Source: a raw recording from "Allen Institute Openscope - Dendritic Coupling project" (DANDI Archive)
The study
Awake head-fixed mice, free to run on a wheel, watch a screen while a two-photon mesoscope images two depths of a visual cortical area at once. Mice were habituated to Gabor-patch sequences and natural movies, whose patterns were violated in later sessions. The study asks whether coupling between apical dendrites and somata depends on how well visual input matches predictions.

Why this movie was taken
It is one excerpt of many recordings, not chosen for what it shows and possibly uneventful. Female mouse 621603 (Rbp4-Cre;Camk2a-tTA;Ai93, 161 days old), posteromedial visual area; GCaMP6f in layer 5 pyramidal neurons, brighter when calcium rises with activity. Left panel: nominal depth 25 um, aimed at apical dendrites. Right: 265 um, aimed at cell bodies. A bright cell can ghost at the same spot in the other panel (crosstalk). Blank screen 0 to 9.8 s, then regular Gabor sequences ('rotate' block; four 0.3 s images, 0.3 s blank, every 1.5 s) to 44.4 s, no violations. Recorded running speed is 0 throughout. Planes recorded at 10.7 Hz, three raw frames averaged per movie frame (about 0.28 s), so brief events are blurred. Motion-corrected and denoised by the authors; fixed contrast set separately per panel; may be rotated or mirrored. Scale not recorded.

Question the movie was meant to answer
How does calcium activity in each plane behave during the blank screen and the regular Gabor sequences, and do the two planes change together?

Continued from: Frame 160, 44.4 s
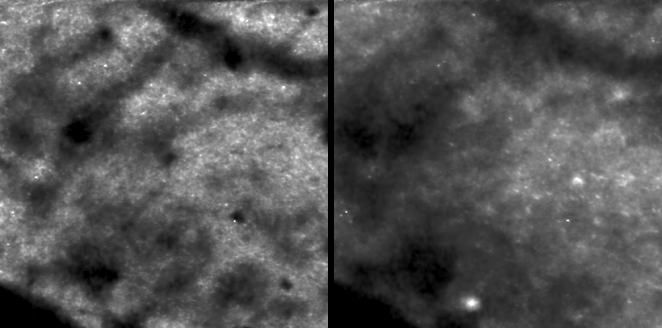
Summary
Layer 5 pyramidal neurons receive input at basal dendrites near the soma and in an apical tuft near the pia. Spikes can travel up the trunk and dendritic calcium spikes can drive bursts, so GCaMP6f may rise in one compartment or both. Here activity was sparse, local and cell-specific throughout. Under the blank screen, cells fired spontaneously: an offset deep-and-tuft event peaked near 1.4 s, and a deep profile stayed active from 5.3 s with a stronger burst at 7.8 s. The Gabors (from 9.8 s) brought no visible population change; local events came at about the same rate before and after (deep plane about 1.5 and 1.6 per second, tuft plane 1.9 and 2.1). Several profiles fired repeatedly, one at 7.8, 18.2, 26.3 and 35.8 s. The largest event was a deep burst near the large vessel, starting at 28.2 s, renewed at 30.7 s and clearing slowly to about 40 s. Strong tuft events came at 19.6, 29.9, 30.7 and 40.5 s. A rounded body near the tissue edge, probably a soma, was active at the start, at 30 to 35 s and from 39 s to the end.

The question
The movie answers this partly. Brief local transients occurred in both planes before and during the Gabors, and neither plane's background followed the 1.5 s sequence; a brief shared response above about 1 percent of the background would probably have shown. No cell answered reliably at one phase. Weaker or rarer cell-specific responses remain possible over about 23 sequences. Distinct deep and tuft structures changed together only occasionally: near 1.4 s, at 23.7 s, at 28.5 to 28.8 s, and at 30.7 s, when branches beside the large vessel brightened with a thin deep process. Many events lacked a partner (7.8, 19.6, 36.6, 40.5 s), apart from weak same-position spots that are probably crosstalk. The diffuse backgrounds did move together (correlation 0.90, a few percent, high at 7.8 s and 29 to 32 s). In the deep plane these changes were equally large over dim and bright areas, and such co-movement appeared in the other recordings checked, so an optical or blood-volume effect may contribute and they are no evidence of soma-tuft coupling. In mouse V1 about 40 percent of somatic events fade before the distal tuft, while nearly all tuft events appear in the soma (PMC6974354). Missing tuft partners are therefore expected, and missing deep partners probably mean somata outside the plane. Shared identity was never traced, so neither coupling nor independence within a cell is shown.

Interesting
1. The cell near the large vessel kept calcium above rest for over ten seconds, while its thin extension returned to its pre-burst level by about 36 s. This could mean low-rate spiking, slow calcium removal from a larger compartment or unusual excitability. I am confident it was prolonged, but unsure why. Test with unsaturated traces, repeated sessions and targeted electrical recording.

2. Tuft branches fired together without a deep partner at 19.6 s, and the same lateral-border branches flared at 29.9 and 40.5 s. This could be a dendritic spike that failed to engage the soma, or, more likely, trees whose trunk and soma lie outside the deep plane. Confidence in somatic independence is low. Test with sparse labelling, volumetric imaging to trace the tree and crosstalk subtraction.

3. The rounded body near the tissue edge had separate bouts whose rises averaged about 0.9 s into a sequence, while the mouse stayed still. Among some 50 sites examined, one such match is expected by chance, and it was silent for most of the first 13 sequences. Confidence in any link to the Gabors is low. Test with many trials aligned to each image, shuffled controls and pupil tracking.

